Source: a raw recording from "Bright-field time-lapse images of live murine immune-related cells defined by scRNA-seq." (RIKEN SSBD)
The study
The depositors filmed single live mouse cells in bright field, then isolated them with an automated cell picker and profiled them by single-cell RNA sequencing, which gave each cell its type. One set covers three cell lines (T cell, leukemia, hematopoietic progenitor); the other covers primary blood CD4+ T, CD8+ T and B cells.

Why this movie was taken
It is one of many recordings pairing a cell's appearance over time with its sequenced type, and was not chosen for any event. This cell was typed as the hematopoietic progenitor line; the three lines were apparently imaged as a mixture (inferred from the file name). Greyscale transmitted light, Nikon Ti2-E, 20x objective, one focal plane; brightness is optical contrast and depends on focus, not a reporter. 30 frames, 1 min apart, 0 to 29 min. The field is a 32 x 32 µm crop, enlarged 4x from 100 x 100 px (0.08 µm per pixel as shown), with fixed contrast and no averaging. The crop appears re-centred on the cell in each frame, so travel across the dish cannot be read. No treatment or control is recorded; medium, temperature and substrate are unknown.

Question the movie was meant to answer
No movie-specific question is recorded; what do the cell's outline, shape and internal texture look like over 29 min, and do they change?

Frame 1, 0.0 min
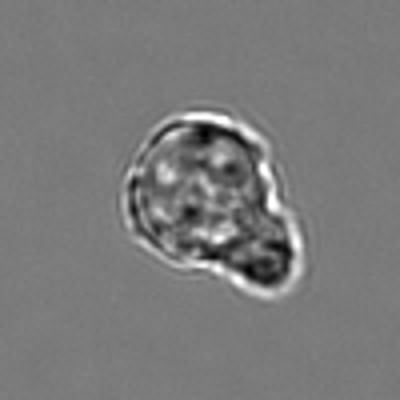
This cell comes from a mouse hematopoietic progenitor line, a blood-forming cell of the kind that usually grows in suspension or loosely attached. Such cells typically have a large nucleus in a thin rim of cytoplasm, and an actomyosin cortex under the membrane sets their shape. When related cells polarise, they can form an actin-rich front and a rear knob, the uropod, as cultivated human CD34+ progenitors do (PMC2794375). The recording asks how far this unlabelled cell remodels its outline and interior in half an hour, to be set beside its RNA profile.

The cell is already polarised: a rounded body about 12 µm across narrows at a shallow waist into one blunt lobe, giving a long axis of roughly 17 µm. A smooth second contour runs about 1 µm inside the membrane, but only along the flank away from the lobe. It could be the nuclear edge, a thin membrane fold or an optical repeat of the outline, so the nucleus cannot be placed with confidence; the mottling could be nucleoli, chromatin or organelles. The lobe holds dense, granular material right to its tip, so it probably contains displaced cytoplasm and organelles, which fits a uropod better than a fresh, clear bleb. One frame cannot show whether it leads or trails. The continuous edge and structured interior suggest an intact cell, with no sign of fragmentation.

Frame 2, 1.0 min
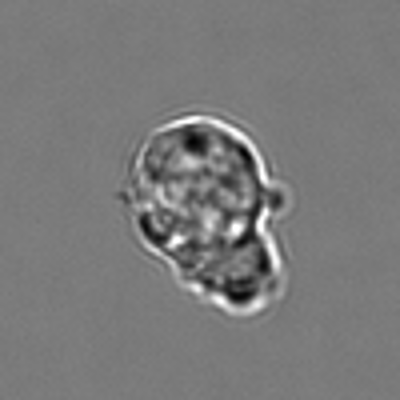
The progenitor cell keeps its polarity and shifts its shape only slightly toward the lobe within a minute. The main body narrows by about 1 µm, from roughly 12 to 11 µm, while the lobe broadens by less than 1 µm and the long axis stays near 17 µm. Mild cortical contraction around the body could squeeze some cytoplasm through the waist, but a small roll would look the same, so a transfer of contents is not established. The lobe now points along an axis swung by about 10°, so either the cell has turned or the lobe has shifted around it.

A new round knob 1–2 µm across sits on one flank just above the waist. It is probably a small bleb, formed where membrane lifted off a weak spot in the cortex: blebs in other cells stop expanding after about 10–30 s (PMC4632591), so one can rise between two frames. A short protrusion seen end-on or an attached vesicle is possible. A fainter speck beside the opposite flank is harder to assign.

The inner contour seen at the start has faded, as a bleb, tilt or focus could explain.

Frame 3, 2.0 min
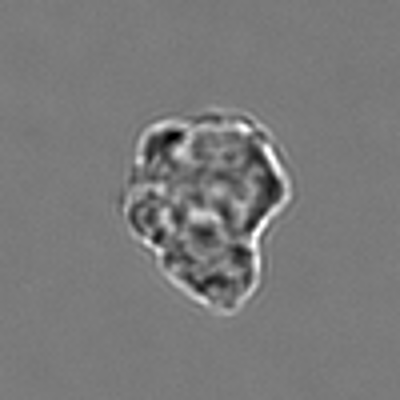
The progenitor cell is now remodelling its cortex at several sites at once, while its main axis persists. The body broadens from about 11 to 12.5 µm and loses its smooth outline, forming blunt bulges on both flanks and at the end away from the lobe, with shallow notches between them. Local contraction beside weaker patches of cortex would produce this, as pressure pushes cytoplasm out wherever the actomyosin yields. A thin, pale cap about 1 µm deep outside the bright edge at the far end could be a shallow bleb or thin lamella, though an edge at another height could look similar.

The flank knob is no longer separate; a broad, angular shoulder occupies about the same place, so the knob probably retracted or merged into it. The lobe persists but tapers toward its tip, so its slight broadening was not sustained. The interior has also rearranged, and no nuclear edge can be made out. The continuous boundary favours active shape change over cell breakup.

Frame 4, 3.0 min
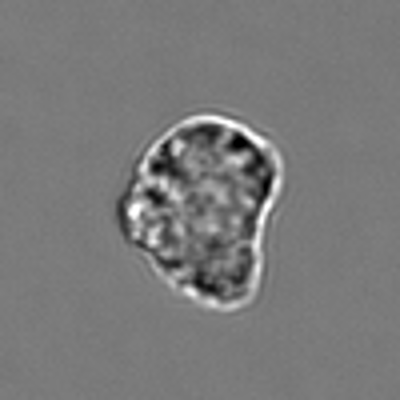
The progenitor cell has smoothed most of its cortex and now confines its irregular membrane to one flank. The end away from the lobe has become a continuous rounded arc: its blunt bulges and notch are gone, as is the thin cap, so the cap was short-lived if it was a bleb or lamella. Actin and myosin probably reassembled under the bulged membrane and pulled it in, as happens within a minute or so when blebs in other cells retract.

The shoulder that replaced the early knob persists, with a ragged edge and a thin, dark-rimmed fringe about 1 µm deep outside coarse granules. It may be a lasting weak cortical site or a small ruffle, though tilt could also change how this edge looks. The waist has become shallower and the lobe merges more broadly with the body, shortening the cell slightly to about 16 µm. Its polarity is therefore weaker but not lost. Granules crowd the periphery around a more even centre, possibly the nucleus, although no clear envelope confirms it.

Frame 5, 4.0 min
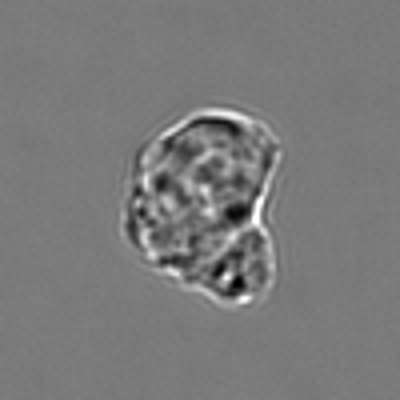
The progenitor cell creases at the base of its lobe without narrowing its neck. On the flank opposite the ragged shoulder, the smooth waist has sharpened into an angular cleft, and a pale line about 5 µm long runs from it across the lobe's base. The neck itself stays as wide as a minute earlier, and the line fades before it reaches the other flank. Local actomyosin contraction may have drawn the membrane into a fold there; the line could also be an internal boundary pressed against the neck, or the lobe overlapping the body at another height. The earlier continuity between lobe and body argues against a separate attached cell, and a one-sided crease is weak evidence for division.

High-contrast granules now sit near the lobe's tip, consistent with organelles gathered in a uropod, though no travel direction confirms it. The body's far end has become angular, with a thin, faint-edged corner above the cleft. The fringe on the opposite flank has lengthened, suggesting that the cortex there is still yielding or ruffling. Peripheral granules look less stark, which focus alone could explain.

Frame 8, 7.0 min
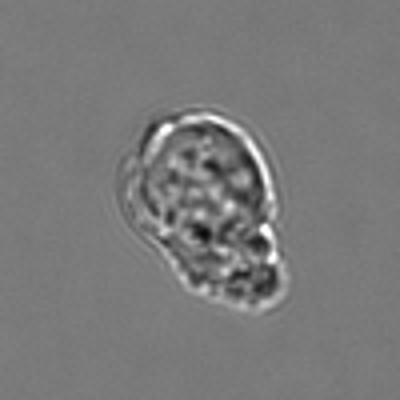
The progenitor cell loses the crease at its lobe and keeps shifting the site where its cortex bends. Within a minute of the 4 min cleft, the line across the neck vanishes and the waist relaxes into a smooth concavity, so it was a passing fold rather than a lasting partition, and division becomes less likely. By 6 min a sharp notch cuts in from the opposite side and sets the lobe off as a rounded knob, while small blunt bumps sit on the flank above the waist. Both notch and bumps are gone by 7 min, consistent with a brief contraction at the neck and brief blebs pulled back.

Between 6 and 7 min the flank opposite those bumps gains a thin, nearly granule-free veil about 2 µm deep and 7 µm long, outside a curved inner contour. It is probably a shallow bleb, with membrane lifted off its cortex, or a thin lamella. The inner contour could be the cortex left behind or the nuclear edge. The cell is again 17–18 µm long and its lobe has become narrow, while coarse granules crowd the lobe and the body looks more even, which would fit organelles displaced toward a uropod-like end.

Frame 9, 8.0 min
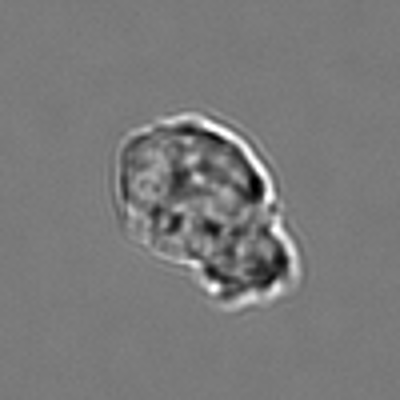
The progenitor cell fills the protrusion it raised a minute earlier, makes that flank part of the body, and swells its lobe. The thin veil and the curved contour beneath it are gone, and mottled contents now reach almost to a sharp, dark-lined membrane, leaving only a narrow pale fringe nearer the lobe. In blebs of other cells, the old cortex dissolves as a new one forms under the lifted membrane, and cytoplasm flows in. That could explain this sequence, though a roll of the cell could also hide the contour.

The body is now angular, with a corner where it expanded and a flatter opposite flank. The outer lobe widens by about 2 µm, from roughly 6 to 8 µm, while the cell keeps its length near 17.5 µm, so cytoplasm has probably moved into the lobe. Indentations on both sides set it off, but the granular interior remains continuous, so this is not evidence of division. The body's texture has become patchier, with a paler area in the expanded flank, so a body filled by one even nucleus is harder to defend.

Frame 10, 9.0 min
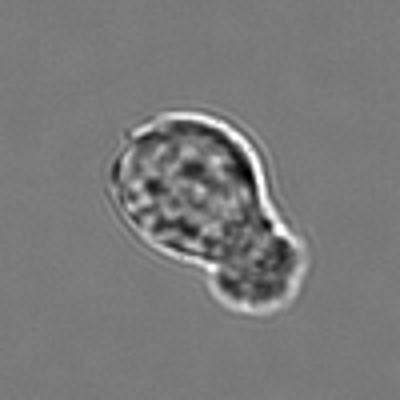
The progenitor cell now pulls its body cortex taut and draws the neck in, turning an angular outline into a smooth pear with a distinct lobe. The corner from the recent expansion has rounded off and the narrow pale fringe has gone, so that flank has been fully taken into the body, as expected if actomyosin reassembled beneath the membrane. The neck narrows from about 7 to 6 µm, the lobe becomes a rounder knob about 8 µm wide, and the cell reaches roughly 19 µm. Cortical tension around the body and neck is probably pushing cytoplasm into the lobe, though granules still run continuously through the neck.

Coarse, dark granules replace the paler patch in the body, so organelles may have moved into the expanded flank, although a focus shift could also contribute. At the end away from the lobe, a thin crescent under 1 µm deep lies outside an inner contour, probably a small new bleb or fold.

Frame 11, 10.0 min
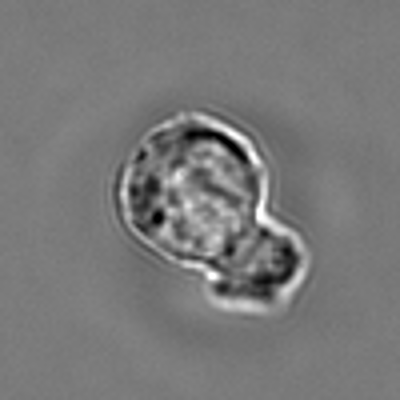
The progenitor cell rounds its body against a sharply set-off lobe. The body becomes almost circular, about 11–12 µm across, and the flank that sloped smoothly into the lobe at 9 min now meets it at a sharp notch. The neck is still about 6 µm wide, so cortical contraction has probably reshaped the junction without closing it. The small crescent at the far end is gone, consistent with a bleb or fold taken back, and the lobe's outline turns from round to blunt and angular.

Inside, a paler, finely mottled domain, roughly 7 by 9 µm, fills the body toward the neck, and dark granules collect at the far end and around the lobe's tip. This could be a large nucleus with organelles displaced to both ends, which would not be a simple uropod layout. The reading is weak, however: a broad dark halo surrounds the cell at this minute only, so focus or illumination differed, and the pale domain and the dark crescent under one flank may owe much of their contrast to that.

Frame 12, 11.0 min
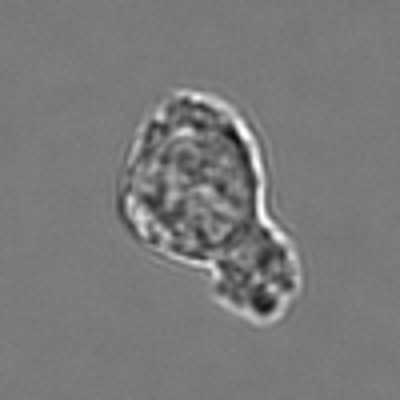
The progenitor cell stretches along its axis, pushing out the end of the body away from the lobe while the lobe narrows. The round body becomes an egg, its far end advancing nearly 2 µm relative to the neck, and the cell reaches about 20 µm. The new dome already holds mottled, granular material, so cytoplasm has moved in with the membrane. Cortical tension along the flanks probably drives this against a softer cortex at the far end, and could mark a leading front, but travel cannot be read.

The sharp notch on one side of the neck relaxes into a smooth curve, while the other persists. The lobe thins from about 9 to 7 µm and gathers a dark, round inclusion about 2 µm across at its tip, possibly a vacuole or organelle cluster.

Curved contours now bound the mottled domain toward both dome and neck, strengthening the case for a large nucleus. The dark granules at the body's edge have faded, though focus could explain that.

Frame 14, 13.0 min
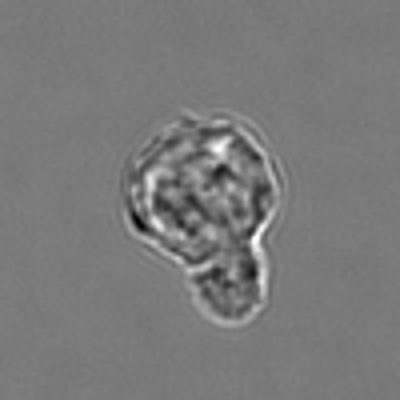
The progenitor cell withdraws the far-end dome it had just pushed out, then draws in its lobe. By 12 min the dome is gone and the body has rounded, shortening the cell from nearly 20 to about 18.5 µm. In the next minute the body holds its size while the lobe loses about 1 µm in length and roughly a quarter of its area, bringing the cell to about 17.5 µm. Cortical contraction probably drove the dome's contents back first and then acted on the lobe, so the dome was not a sustained leading front.

The lobe becomes ragged and faint-edged at 12 min, then a smooth knob 6–6.5 µm wide by 13 min, with its axis swung by about 20° around the body. A pale cleft about 2 µm deep cuts in at one side of the neck, but granules still continue past it, so division remains unlikely. The dark tip inclusion disperses or leaves focus, arguing against a fixed vacuole.

A dark crescent under one flank persists, and by 13 min an inner contour lies up to 2 µm inside the membrane there. It could be the nuclear edge or cortex beneath a shallow bleb; the change in texture with focus or rolling keeps both possible.

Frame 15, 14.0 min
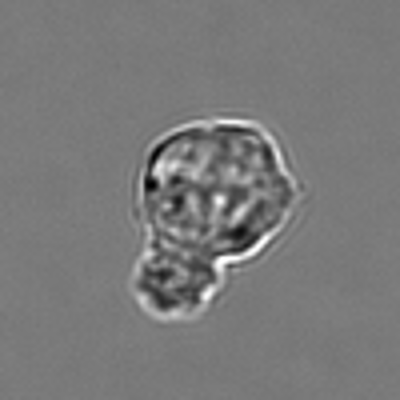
The progenitor cell swings as a unit while it reshapes its cortex. The lobe turns about 40° around the body, and the compact dark inclusion near the flank turns by roughly 30° in the same direction. If that inclusion is the remnant of the earlier dark crescent, the whole cell has rotated, as a loosely attached cell can, rather than the lobe migrating around it.

The lobe keeps its size, between 6 and 7 µm wide, and the pale cleft relaxes into a shallow concavity crossed by faint curved lines, while the opposite side of the neck sharpens into a notch. Contraction has probably shifted across the neck, which stays about 6 µm wide with granules running through it, so closure still looks unlikely.

The inner contour has gone and the far end forms a smooth arc, which favours a shallow bleb taken back over a nuclear edge, although rotation or focus could also hide it. One flank now bulges into a small granular corner, probably a new soft spot in the cortex.

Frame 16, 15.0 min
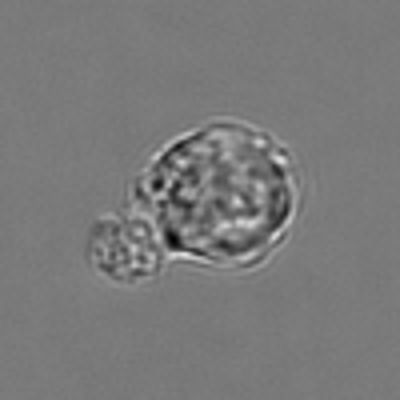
The progenitor cell sets its lobe off more completely than at any earlier time by narrowing the neck. Within a minute the neck falls from about 6.5 to 5 µm and the lobe rounds into a faint-edged, granular knob about 6 µm wide that holds a ring-like vesicle. The lobe keeps at least three-quarters of its area and the body, about 12 µm wide, does not grow, so little cytoplasm has been drawn out of it. A pale boundary now crosses the neck, and granules no longer run visibly through it. Contraction around the neck probably drives this. The lobe has also lost the bright rim it had a minute ago, so it has probably tilted to another height, which would exaggerate the separation. My earlier view that closure was unlikely is therefore less secure: the lobe could reopen or be shed as a fragment; its small size gives no support for ordinary division.

The lobe swings another 35° or so around the body, but the dark inclusions do not clearly follow, so whole-cell rotation is less certain. The flank corner is gone, and tiny bumps at the far end may be new blebs.

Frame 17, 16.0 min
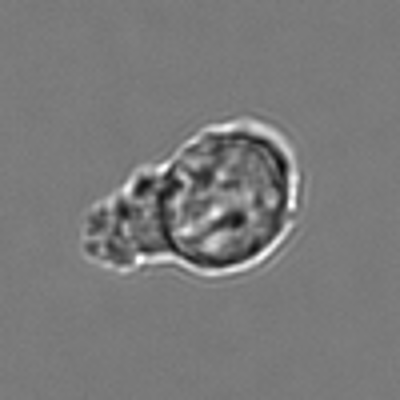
The progenitor cell reopens its neck and joins the pinched-off lobe back into a broad tail, so the lobe was not shed and the 15 min boundary was a passing constriction or a tilt. The neck is now nearly 7 µm wide, and granular cytoplasm runs from it to the blunt, knobbly tip. Dark inclusions that probably lay at the body's neck-side margin now sit in the tail's base, suggesting that cytoplasm there has joined the tail as contraction around the neck eased.

An almost complete dark contour, about 10 µm across, now encloses the body and crosses the tail's base. Elsewhere it simply follows the membrane at a small, even distance, as the dark edge fringe of a rounded cell does. It is therefore most simply the rim of a rounded body lying at a different height from the tail it overlaps; a large nucleus close beneath the membrane could look similar. The tiny far-end bumps are gone, consistent with retracted blebs.

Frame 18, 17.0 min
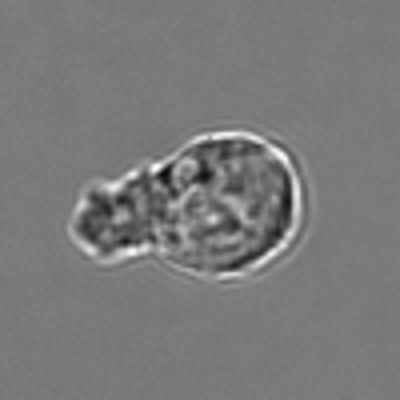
The progenitor cell fills and tightens the reopened tail, keeping tail and body joined. The tail's knobbly tip becomes a smooth, blunt wedge, its outer part widens slightly to about 6.5 µm, and the cell lengthens from roughly 18.5 to 19.5 µm, about as long as it was with its far-end dome at 11 min. Cytoplasm has probably continued to enter the tail while actomyosin pulled its uneven membrane taut. The neck stays nearly 7 µm wide with granules running through it, which further weakens the idea of shedding.

The dark contour across the tail's base is gone, leaving only a crescent near the body's far end, as expected if body and tail have settled into one plane. The body's pattern keeps nearly its orientation, turning only slightly with the tail, which argues against a large roll. A ring-like structure about 2 µm across now lies at the body's neck-side flank, possibly a vesicle or vacuole, though its link to the lobe's ring at 15 min is unknown.

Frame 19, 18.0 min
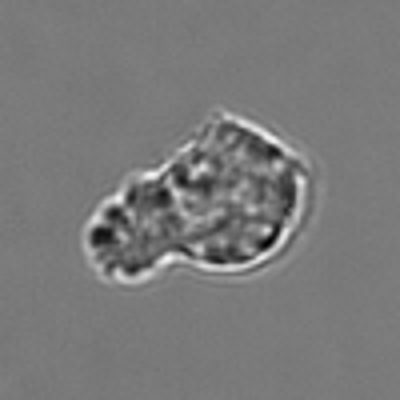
The progenitor cell pushes out one flank of its body again while its tail swells, so the taut, smooth shape of 17 min lasted only about a minute. The rounded flank on the ring's side becomes a sharp corner, with a nearly straight edge about 7–8 µm long running from it toward the far end and a thin, faint-edged patch on the side facing the neck. Cortex has probably yielded at the corner while the edge is held taut, as in the angular body at 8 min; a thin ruffle or local adhesion could give the same shape.

The tail's wedge rounds into a broad, scalloped end about 7 µm wide, lined by dark inclusions 1–2 µm across. These are probably organelles or vesicles pressed against the membrane, supporting a cytoplasm-rich tail, though focus may darken them. The neck remains nearly 7 µm wide, with granules continuous through it, so the new notch on one side is not closure. The ring-like structure is no longer distinct, which weakens the case for a stable vacuole.

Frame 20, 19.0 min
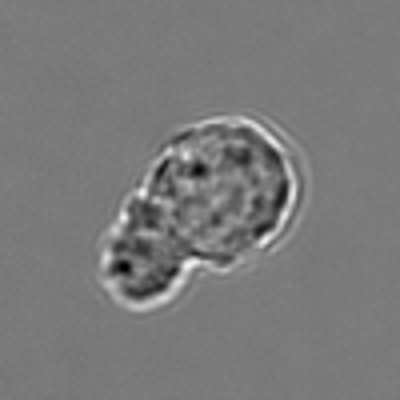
The progenitor cell pulls in its angular flank and rounds its body again, while the opposite flank yields beside the neck. The sharp corner and straight edge of 18 min become a smooth arc around a body about 11.5–12 µm across, so they were probably a passing imbalance of cortical tension; a stable adhesion there is less likely. Where the body meets the notch, a faint-edged lip about 1 µm deep and 4–5 µm long now lies outside a dark inner line, probably a shallow bleb or membrane fold.

The tail swings back by about 25°, reversing the way it had turned from 13 to 17 min. The body's interior pattern turns only a few degrees over the same minute, so the tail has probably moved around the body rather than the whole cell rotating, although texture that changes this fast makes the comparison weak. The tail's end becomes smooth, but one side stays scalloped, so its cortex has tightened unevenly. Fewer dark inclusions line the tip, through redistribution or focus. Granules still run through a neck of at least 7 µm, so tail and body remain joined.

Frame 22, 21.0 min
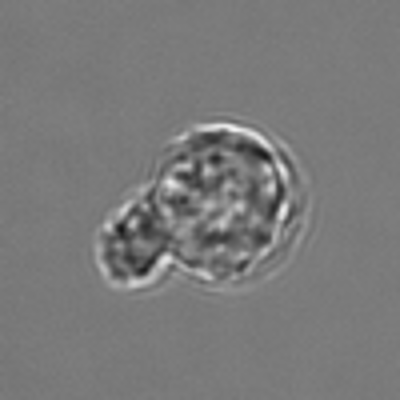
The progenitor cell takes in the lip beside its neck, then rounds its body and draws in its tail, shortening from about 19 to under 18 µm. By 20 min the lip has become part of a smooth flank, consistent with a shallow bleb recovered by new cortex, while the opposite flank and far end turn angular. By 21 min those corners have rounded off too. The tail loses its scalloped side and its area falls by about a quarter, and the neck narrows by nearly 1 µm, so contraction there has probably returned some cytoplasm to the body.

The tail swings 15–20° back the other way, undoing most of its turn of 18–19 min, and the body's dark patches do not clearly follow, which again argues against whole-cell rotation. A curved contour bounds the body at the tail's base, as at 16 min, which a rounded body overlapping the tail would explain; a nuclear edge remains possible. A coarser body texture may reflect focus. The far flank now shows a faint second outline nearly 2 µm from the first. It could be a thin bleb or lamella, but a displaced second image of the cell could give the same double edge.

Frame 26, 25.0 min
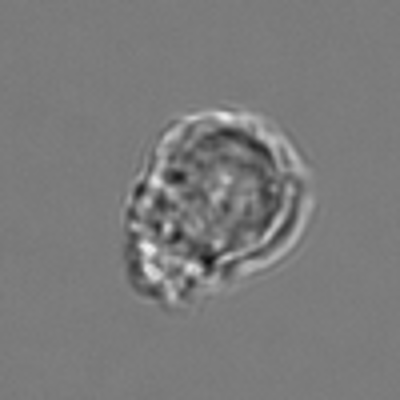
The progenitor cell thins its tail, refills it and swings it, while an apparent veil opposite the tail is probably not a protrusion. By 22 min the tail has lost about 1.5 µm of width and the body is smooth and 12–12.5 µm across, so some tail contents were probably drawn in. The tip reaches as far from the body as before, so the tail thinned rather than shortened. Its contrast also inverts and stays inverted, suggesting that it now lies at another height. The tail broadens again by 24 min, drifts about 10° one way, then swings back by 35–40° between 24 and 25 min and merges with the body with little neck left.

The far flank shows a second pale outline at 23 min and again at 25 min, nearly 2 µm outside the first. A shallow bleb or lamella could look like this, but at both times the cell's inner texture tends to repeat at the same distance and in the same direction as its edge, as at 21 min. Another progenitor from this plate shows an unmistakable displaced second outline at 24 min. A superimposed second image is therefore the likelier cause, and the layout gives no secure front. Granules crowded tailward still fit organelles gathered at one end. The softer body texture is partly instrumental, since background grain fades with it.

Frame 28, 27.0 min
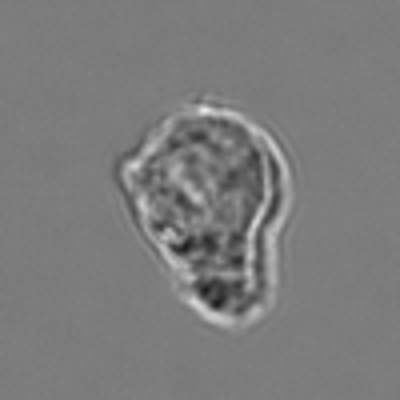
The progenitor cell carries its tail about 50° further around the body, nearly all of it between 25 and 26 min, then lengthens along the new axis. The cell becomes a broad wedge about 16.5 µm long at 26 min. By 27 min it is about 18 µm long, with a tail about 8 µm wide whose ragged end has become a smooth, blunt tip, and the tail is dark again, so it has probably returned to the body's focal plane. Cytoplasm may have been pushed tailward while the cortex there tightened, though the levelling of the tail alone could sharpen its edge.

The pale band that lay opposite the tail at 25 min stays on the same side of the field while the tail swings, so by 27 min it runs beside body and tail. Its spacing holds at about 1.6–1.7 µm along one fixed direction, it follows every bend of the outline, and the gap at 26 min resembles the place where two displaced outlines cross. A protrusion carried by the cell should have turned with it. The band is probably a second image of the cell, as seen plainly in another progenitor from this plate at 27 min, so it does not report cortex, membrane fold or front; a veil held in place by the substrate is the alternative.

The flank opposite the band forms a sharp corner with a nearly straight edge toward the tail, which suggests local tension but could also be sharpened by the doubling. Coarse inclusions remain tailward, still consistent with organelle crowding there.

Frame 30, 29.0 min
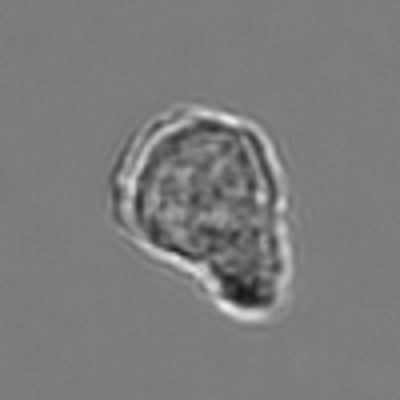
The progenitor cell smooths its outline and ends close to its starting shape. Between 27 and 28 min the sharp corner rounds out, so a lasting attachment there is less likely. The neck notches on the cornered side, then partly relaxes, and the tail persists as a blunt stub packed with dark inclusions, probably crowded organelles. Its axis moves by only 10–15°, so the fast swing of 25–26 min has ended.

A double outline lies along one flank at 28 min and along both flanks by 29 min. At both times the edge and the interior texture repeat about 1.8 µm apart in the same direction as before, although the cell has changed shape. Two separate protrusions would not be expected to do this, so the fringes are probably a second, displaced image rather than membrane lifting on one side while the other is pulled in. For the same reason the pale contour around a smoother domain in the body at 28 min, gone a minute later, is not secure evidence of a nucleus.

The cell ends the recording undivided, intact and about 18 µm long, with its body-and-tail layout retained despite near-continuous remodelling of its outline. Whether the tail is a true uropod remains unproven without travel data.

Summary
This hematopoietic progenitor cell keeps a body-and-tail layout while continually reshaping its surface. A rounded body joins a smaller tail usually rich in granules, and the projected area stays within about 10% of its mean. Actomyosin tension under the membrane probably balances internal pressure; where the cortex yields, a bulge rises and is usually taken in within minutes, as blebs of other cells are (10–30 s to expand, 1–2 min to retract, PMC4632591). Flank bulges appeared at 2 min. A veil rose at 7 min and was filled by 8 min as the tail swelled. The far end stretched the cell to nearly 20 µm at 11 min and withdrew by 12 min, and the tail then drew in. The neck narrowed to about 5 µm at 15 min and reopened by 16 min. The tail lengthened the cell again to 19.5 µm at 17–18 min and thinned at 22 min. It swung to and fro around the body. The pale bands along the flanks from about 21 min are probably a displaced second image of the cell, not protrusions. The cell stayed intact and undivided.

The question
The movie answers this clearly for outline, poorly for internal texture. The cell is about 16–20 µm long, with a body roughly 11–13 µm wide and a blunt tail. Its outline changes from minute to minute: veiled at 7 min, round with a cleft neck at 13 min, angular with a scalloped tail at 18 min, and close to its starting shape at 29 min. The interior is mottled, often with coarser, darker material in the tail (0, 7, 18 and 29 min). Grain size shows no steady trend. Body contrast falls by about half from start to end, but background grain fades too, also in another cell from the same plate, so part of the change is instrumental. No nuclear edge was secure. Shape does not identify the type: three other progenitors examined were mostly rounded, while a leukemia-line cell kept a similar body and tail.

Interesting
1. The neck narrowed from about 6.5 to 5 µm at 15 min, with a pale boundary across it, yet the lobe kept most of its area and rejoined within a minute. At 4 min a line crossed the lobe's base without any narrowing. Brief contraction could crease or constrict the neck without shedding the lobe. Confidence is moderate, because tilt can mimic closure. Myosin and membrane reporters in 3D, with and without blebbistatin, would test this.

2. A thin, nearly granule-free veil rose at 7 min on one flank and was filled a minute later. It could be a shallow bleb or an actin-rich lamella; membrane and F-actin imaging at one-second intervals, with Arp2/3 inhibition, would separate them, since blebs should initially lack actin. Its apparent return at 25–29 min is doubtful: edge and interior repeat about 1.8 µm apart in one fixed direction while the cell turns, and another cell from the plate shows an obvious second outline at 24 and 27 min. Confidence in doubling is fairly high; unprocessed single exposures would settle it.

3. The tail swung by about 125° from start to 17 min, came back by 35–40° by 19 min, went out again by about 30° by 23 min, and returned by about 100° to near its first direction, moving up to 50° in a minute. Early swings could be a loosely attached cell turning, but at 18–19 min the body's interior hardly turned with the tail, which favours a tail moving around the body. Confidence in the swing is high, in its cause low. Uncropped tracking with nuclear, centrosome and uropod markers would distinguish them.

